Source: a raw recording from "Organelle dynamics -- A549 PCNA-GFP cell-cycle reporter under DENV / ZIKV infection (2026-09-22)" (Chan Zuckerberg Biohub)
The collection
Live A549 human lung adenocarcinoma cells, endogenously tagged with PCNA-GFP, were left uninfected (well C2) or infected with Dengue (C3) or Zika virus (C4), each at MOI 5, and filmed in 28 fields per condition to follow a cell-cycle marker and label-free cell appearance over time. Cells were seeded at 70,000 per well and imaged in 3D on the mantis label-free and light-sheet microscope.
This movie: one field of the Zika well, not chosen for what it shows; it may be uneventful. Left: fluorescence, white = PCNA, a reporter of S-phase DNA replication foci. Right: label-free phase of the same field, one plane. 91 frames, 30 min apart, from 3 h to 48 h after infection; virus was added before filming began. 0.227 µm per pixel. Limits: no channel reports which cells are infected; the fluorescence is a projection that may not span the full cell depth, shown at gamma 0.55 with fixed contrast, and the brightest parts can saturate. Bleaching, drift and focus are uncorrected. Fields of one well can overlap, so they are not independent replicates.

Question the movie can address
Do the level and pattern of PCNA signal, and the number, shape and phase appearance of the cells, change over this period in a Zika-exposed well, and if so when and in which cells?

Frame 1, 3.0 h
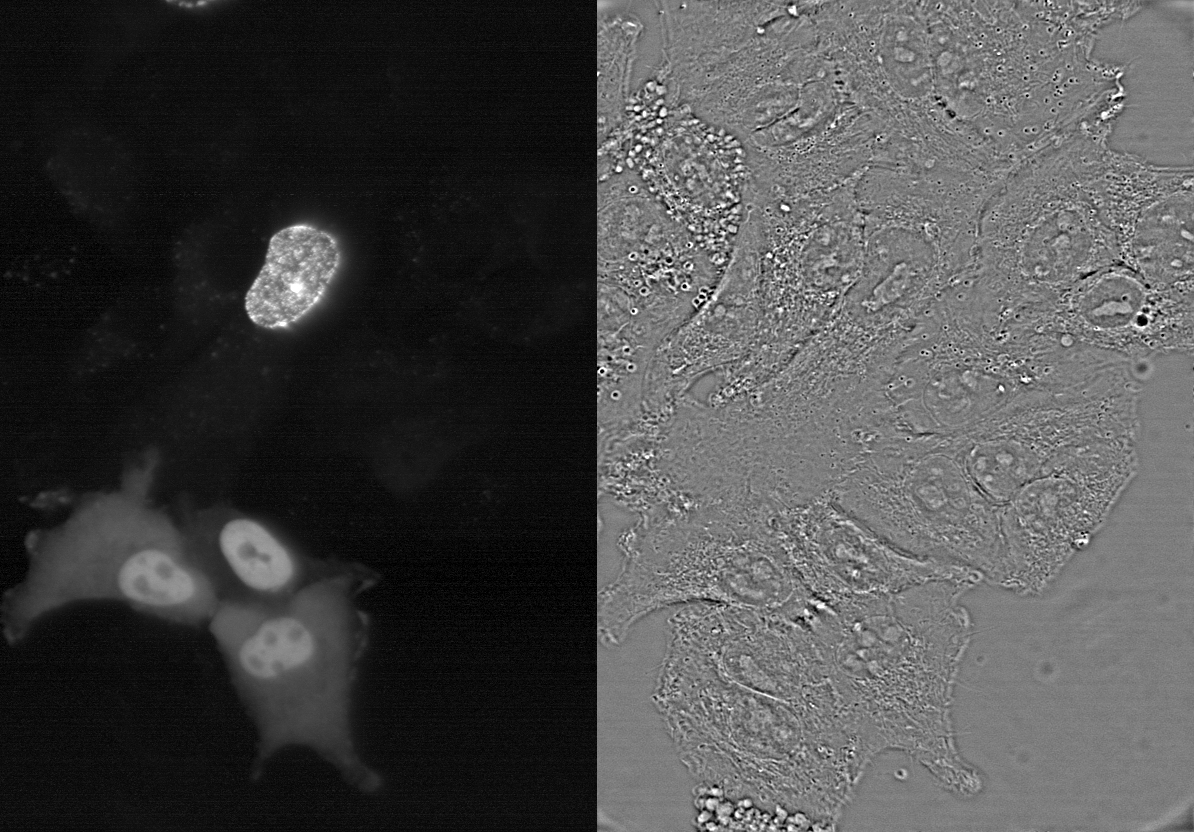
These A549 lung carcinoma cells form a flat epithelial patch with free edges, and each would normally pass through G1, S, G2 and mitosis. PCNA is the sliding clamp that holds polymerases on DNA: outside S phase it is diffuse in the nucleoplasm, and during S phase it gathers into replication foci whose layout shifts as different chromatin is copied. Zika replicates in the cytoplasm on remodelled ER membranes, and in other work it disturbs cell-cycle progression and can cause vacuolation and death. The movie can test whether such changes appear here, though no marker shows which cells are infected.

At 3 h, one cell is in S phase: PCNA fills its nucleus with dense foci, including a rim at the nuclear periphery and a large interior cluster, probably mid S. Three neighbouring cells at the lower edge carry diffuse PCNA that spares the nucleoli, so they are not visibly replicating and could be in G1 or G2; two also hold clear cytoplasmic signal. Most other cells seen in phase have little detectable PCNA-GFP, so their cycle stage is unreadable, perhaps because the tag is weak or absent. Most are well spread with distinct nucleoli. A few are packed with refractile granules or vesicles, probably pre-existing stress or storage, since this is early for viral damage.

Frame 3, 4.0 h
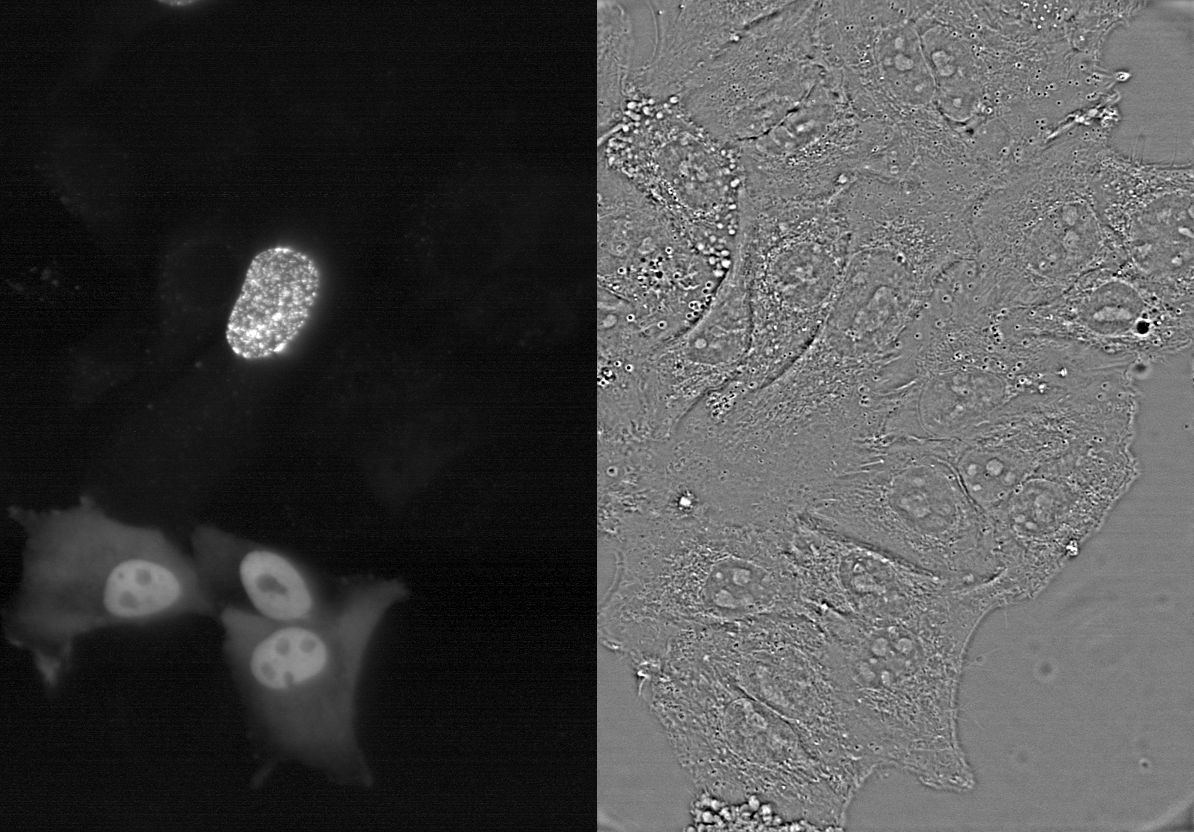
The replicating cell is moving on through S phase. Its PCNA was a fine, crowded mesh with one dominant interior cluster and a nearly continuous peripheral rim. By 4 h it has resolved into coarser, more separate foci, with bright patches gathered toward the lower end of the nucleus and the rim breaking into spots. The clamps are probably being unloaded where copying is finished and loaded onto later-replicating heterochromatin, which fits mid S heading toward late S, although a small change of focus could sharpen the foci too. At this hour, replication in this cell is not visibly blocked.

The three neighbours keep diffuse PCNA with dark nucleoli, so none has entered S phase. They are motile: the left one withdraws a process from its upper side and spreads new ruffled margin, while the lower one shifts its protrusions along the free edge. The patch otherwise keeps its flat, spread cells with clear nucleoli, and no cell visibly rounds up, divides or dies.

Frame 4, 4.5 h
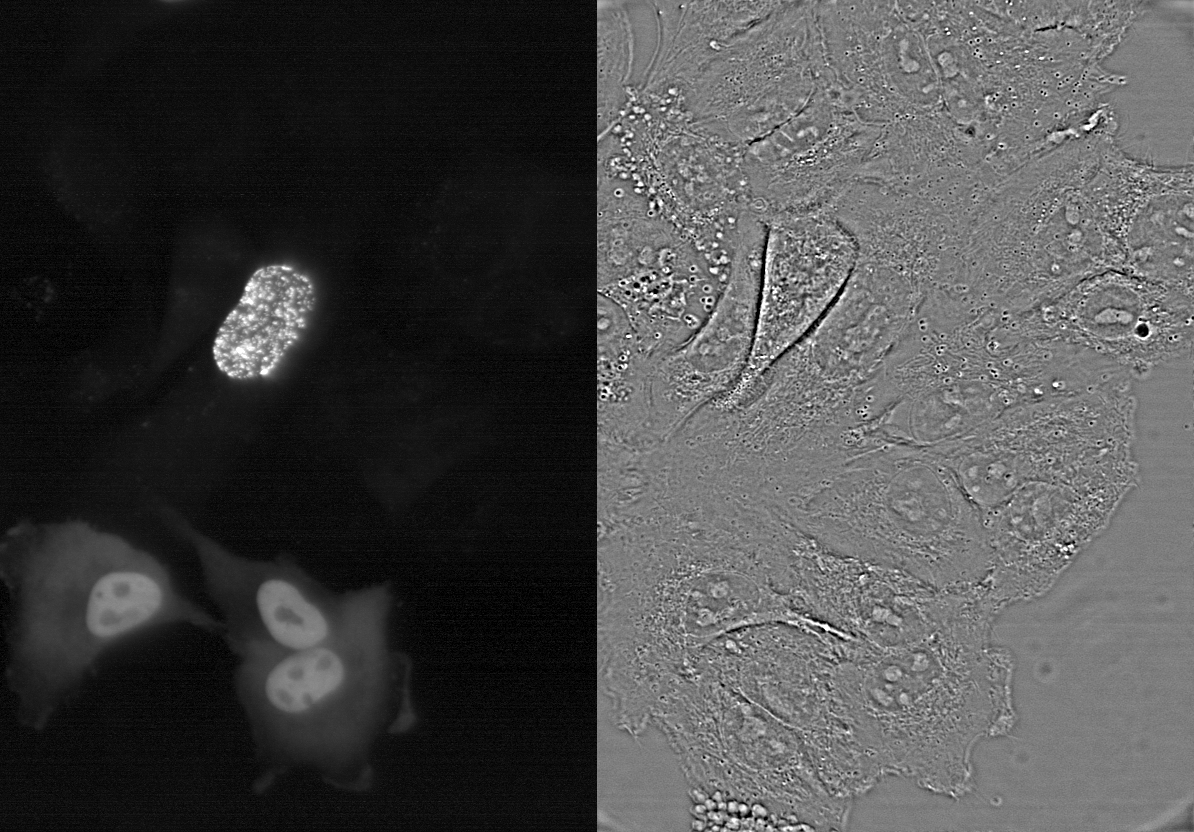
A cell with little detectable PCNA, next to the replicating one, has begun to contract. Its spread body has drawn into a compact wedge with steep, high-contrast edges against its neighbours, and its nucleoli are no longer distinct in this plane. This is probably cortical tension rising as it rounds for mitosis. Retraction from stress is an alternative, and condensed chromosomes are not yet visible.

The S-phase cell keeps replicating: its PCNA foci merge into coarser clumps with wider dark gaps, continuing the shift toward late S. Its nucleus has moved and become bean-shaped, with the hollow facing the contracting neighbour, which may be pressing on it.

The three diffuse-PCNA cells remain out of S phase but keep moving. The left one migrates away and trails a tapered tail, its upper neighbour stretches a thin process toward the patch interior, and the lowest ruffles along the free edge. No change yet points specifically to virus.

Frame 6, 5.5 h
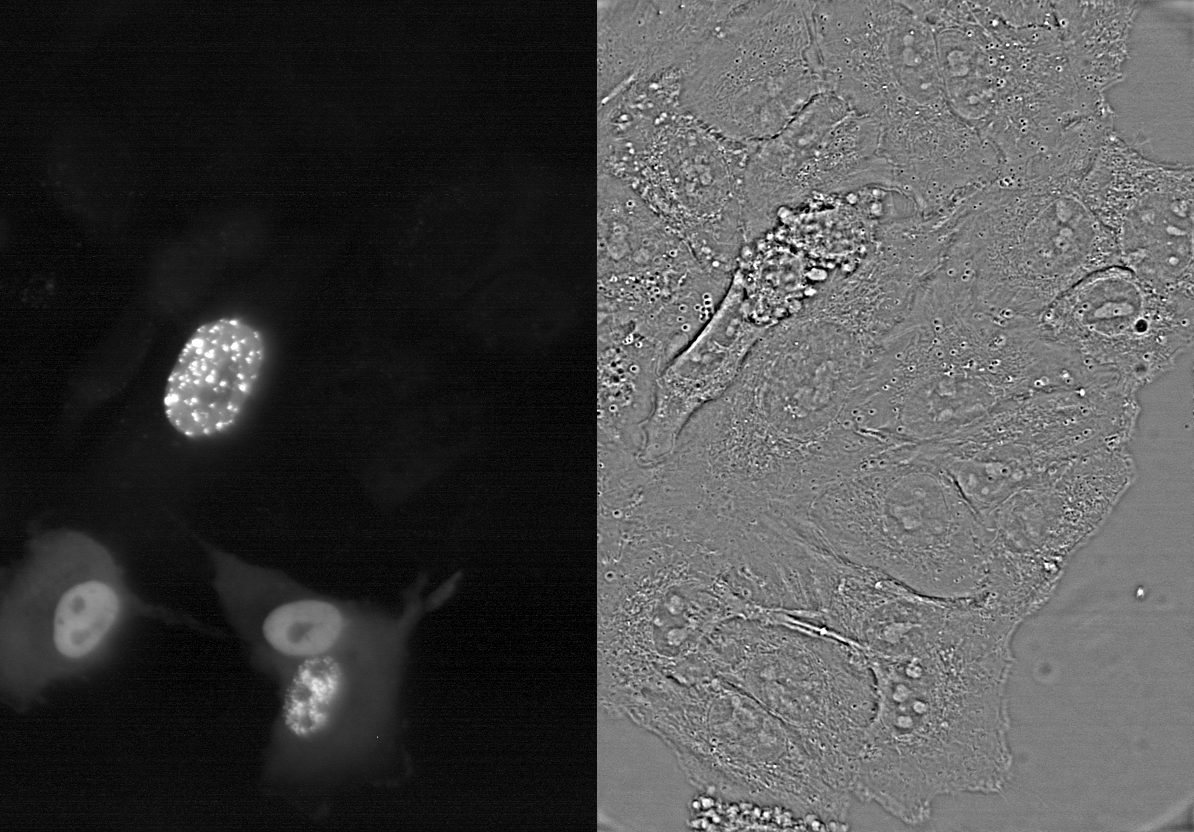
The contracting cell has most likely divided: by 5.0 h it had become two small, round, blebbing bodies, each with a faint PCNA haze, supporting mitotic rounding over stress retraction. By 5.5 h the pair has flattened somewhat but still blebs strongly, as daughters can while their cortex re-anchors to the membrane. Blebbing this heavy could also mark early death, so whether they respread will decide.

The replicating cell is now in late S. Its PCNA has gone from a crowded mesh to fewer, larger, separated foci, while diffuse nucleoplasmic signal has risen between them, as expected if clamps unload from finished regions and concentrate on late-replicating heterochromatin.

The lowest of the diffuse-PCNA cells enters S phase: fine foci appeared by 5.0 h, then coarser patches as the diffuse pool fell. Its nucleus also narrows, but nuclei in uninfected cells of this experiment likewise shrink by about a tenth as foci form, so this need not mean damage. The other two remain diffuse.

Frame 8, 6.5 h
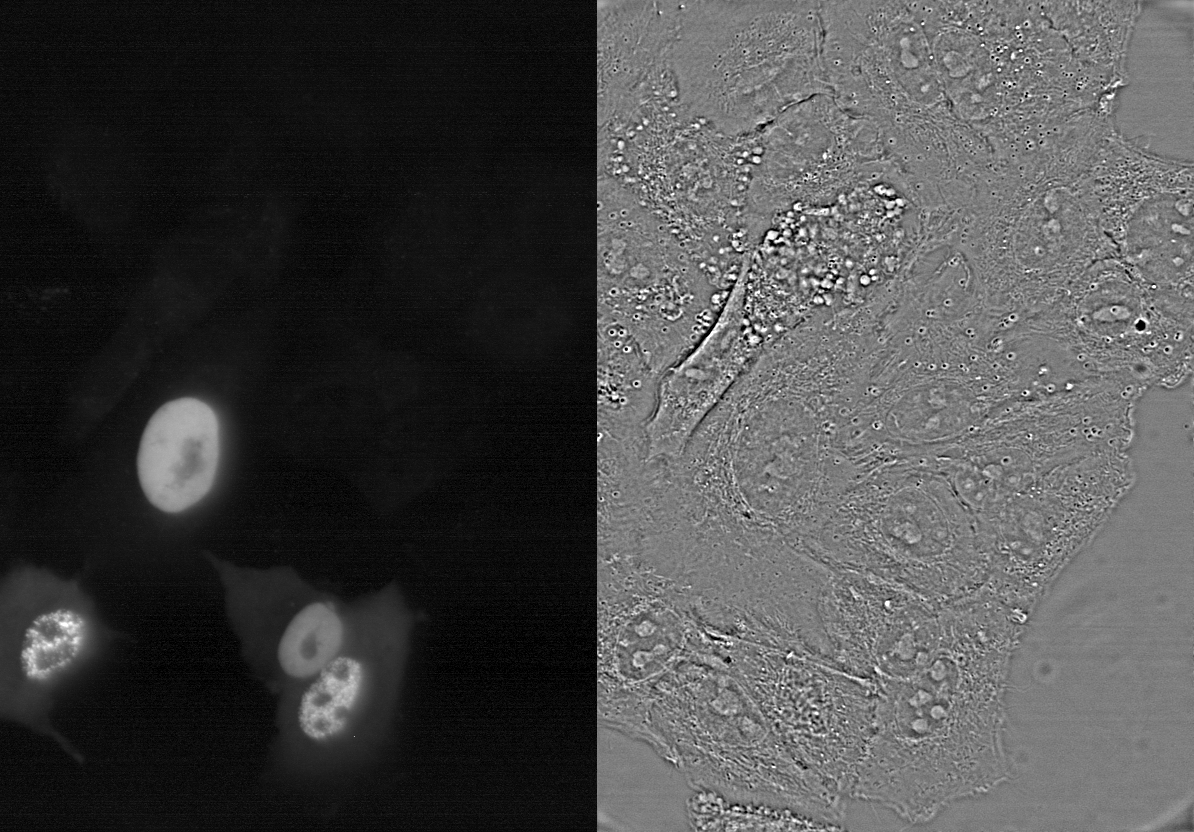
The replicating cell has finished S phase and entered G2. Its large late foci were gone by 6.0 h except for a few points at the nuclear rim and beside the nucleolus, and by 6.5 h PCNA is diffuse. Clamps were probably unloaded from the last heterochromatin and returned to the nucleoplasmic pool, so the bright, uniform nucleus reflects redistribution more than new protein. This cell at least completed replication in the Zika well.

The left lower cell has now entered S: its PCNA was smooth at 6.0 h and crowded with fine foci around the nucleoli at 6.5 h, so it was probably in late G1. The lowest cell keeps its dense foci while its nucleus enlarges again, as expected of early S. Their upper neighbour is still diffuse.

The blebbing mass is flattening and spreading but stays packed with refractile vesicles. That fits post-mitotic respreading, though two daughters are not clearly resolved and stress remains possible.

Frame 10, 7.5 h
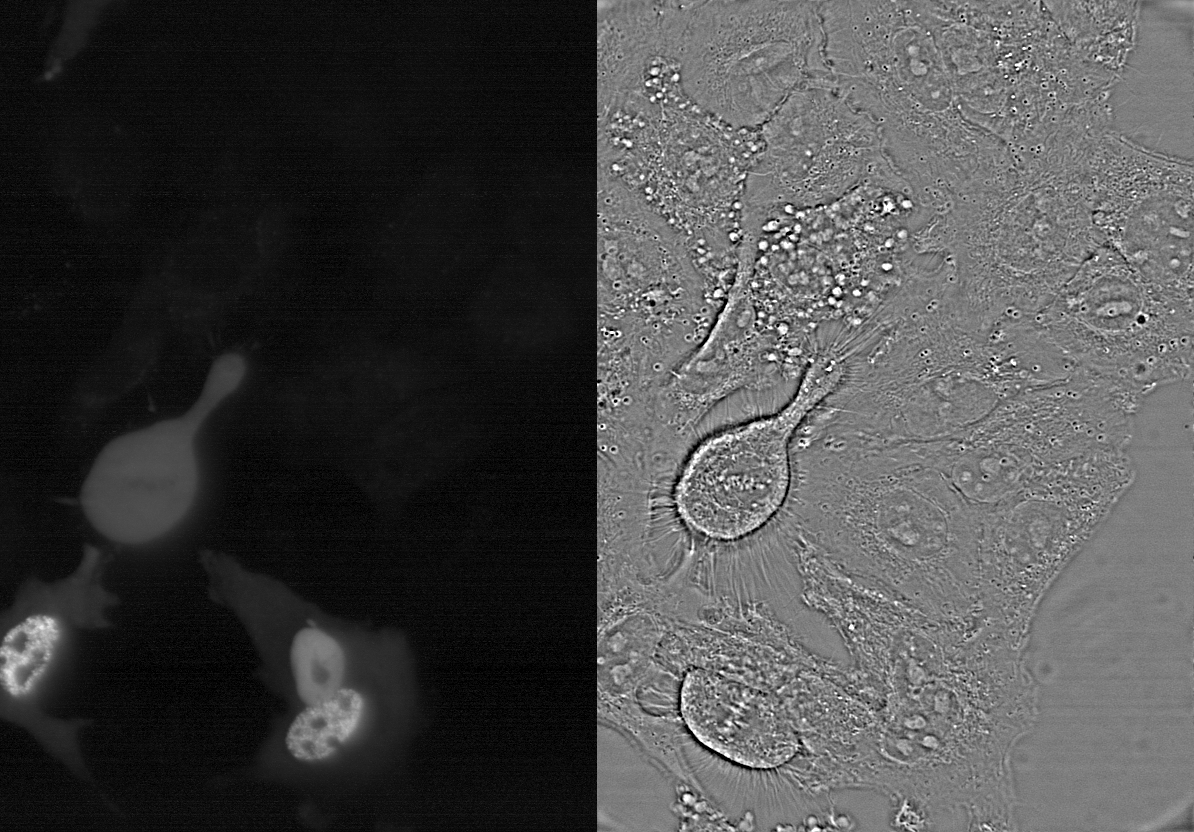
The cell that finished S phase has entered mitosis. Its nucleus was still intact and full of diffuse PCNA at 7.0 h. By 7.5 h the envelope has broken down and PCNA has spread through the whole rounded cell, leaving a narrow dark band where condensed chromosomes exclude it. Phase shows a matching row of chromosomes, probably a metaphase plate. The nuclear dimming is mostly dilution into the cytoplasm, not PCNA loss. Retraction fibres and one thick, unretracted process still tether the cell to its old footprint. Its last foci were seen at 6.0 h, so G2 lasted only about 1 to 1.5 h, which is short, and no G2 block is evident here.

A second cell near the free edge, with little detectable PCNA, has also rounded, with retraction fibres and a probable chromosome plate.

The two lower S-phase cells keep replicating, although foci in the lowest look finer and dimmer. Their neighbour stays diffuse. The vesicle-laden body continues to flatten, which favours recovery over early death.

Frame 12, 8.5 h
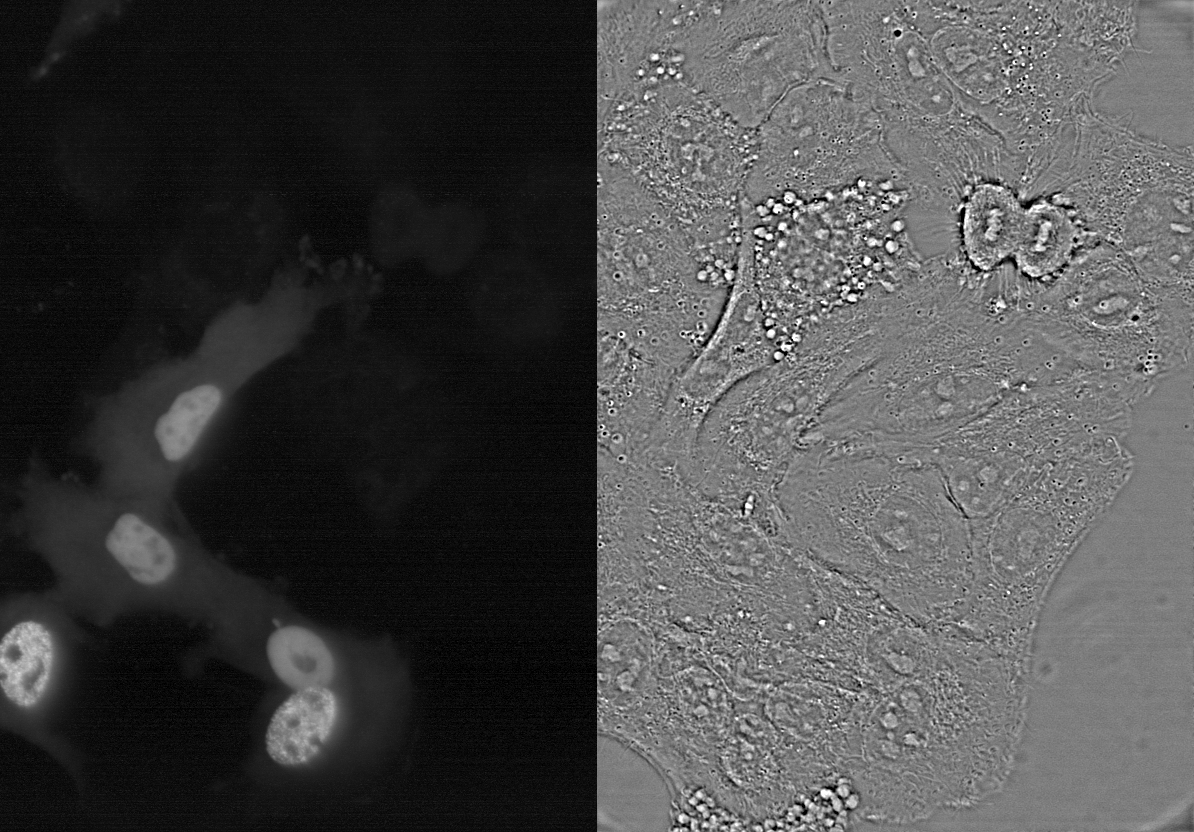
The PCNA-bright mitotic cell has completed division: by 8.0 h it had become two flat daughters with small, lobed nuclei. By 8.5 h these nuclei are larger, smoother and brighter, with dark nucleoli returning, so rebuilt envelopes are probably importing PCNA from the cytoplasm as chromatin decondenses. The absence of replication foci fits early G1. The daughters have respread without heavy blebbing, and the upper one extends along the process its mother never withdrew.

The second rounded cell also flattened by 8.0 h, and close-set nuclei in its place probably belong to its daughters. A third, PCNA-faint cell went from flat at 8.0 h to a furrowed pair with separated chromosome masses at 8.5 h, a fast passage to late anaphase or telophase.

Both lower S-phase cells still replicate with fine foci, and their neighbour stays diffuse. The vesicle-laden body keeps flattening with many vesicles at its margin; newly divided pairs in uninfected cells of this experiment look the same, so the vesicles point to respreading rather than viral damage. No mitotic block is evident in these cells.

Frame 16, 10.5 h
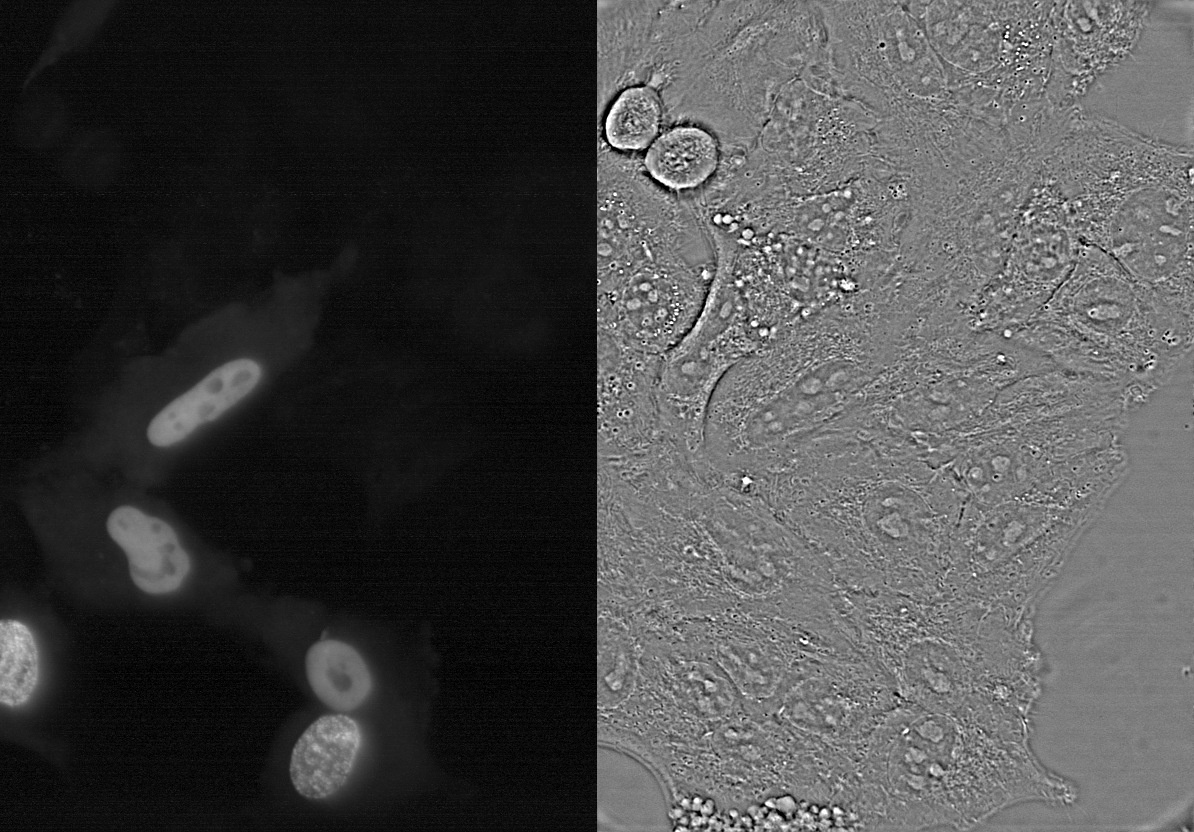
The two PCNA-bright daughters are settling into G1. Their nuclei grow steadily as chromatin decondenses and PCNA is re-imported, while nuclear signal stays diffuse and nucleoli become distinct. The upper nucleus stretches into a rod along its elongated cell, probably shaped by cytoskeletal tension; the lower stays lobed and folded, probably from uneven reassembly or compression.

Both lower S-phase cells retain foci, the lowest now for about 5.5 h. Its pattern has become patchier and less contrasted, which fits progression, although focus could contribute. Their neighbour remains diffuse.

PCNA-faint cells keep dividing: the telophase pair was flat by 9.0 h. A granular cell was spread at 9.5 h, a contracted wedge at 10.0 h and two round bodies at 10.5 h, probably daughters. A blebbing pair nearby, seen at 9.5 h, also respreads.

The vesicle-laden body flattens further, loses many vesicles and reveals nucleoli, completing its recovery. No virus-linked arrest or death is evident.

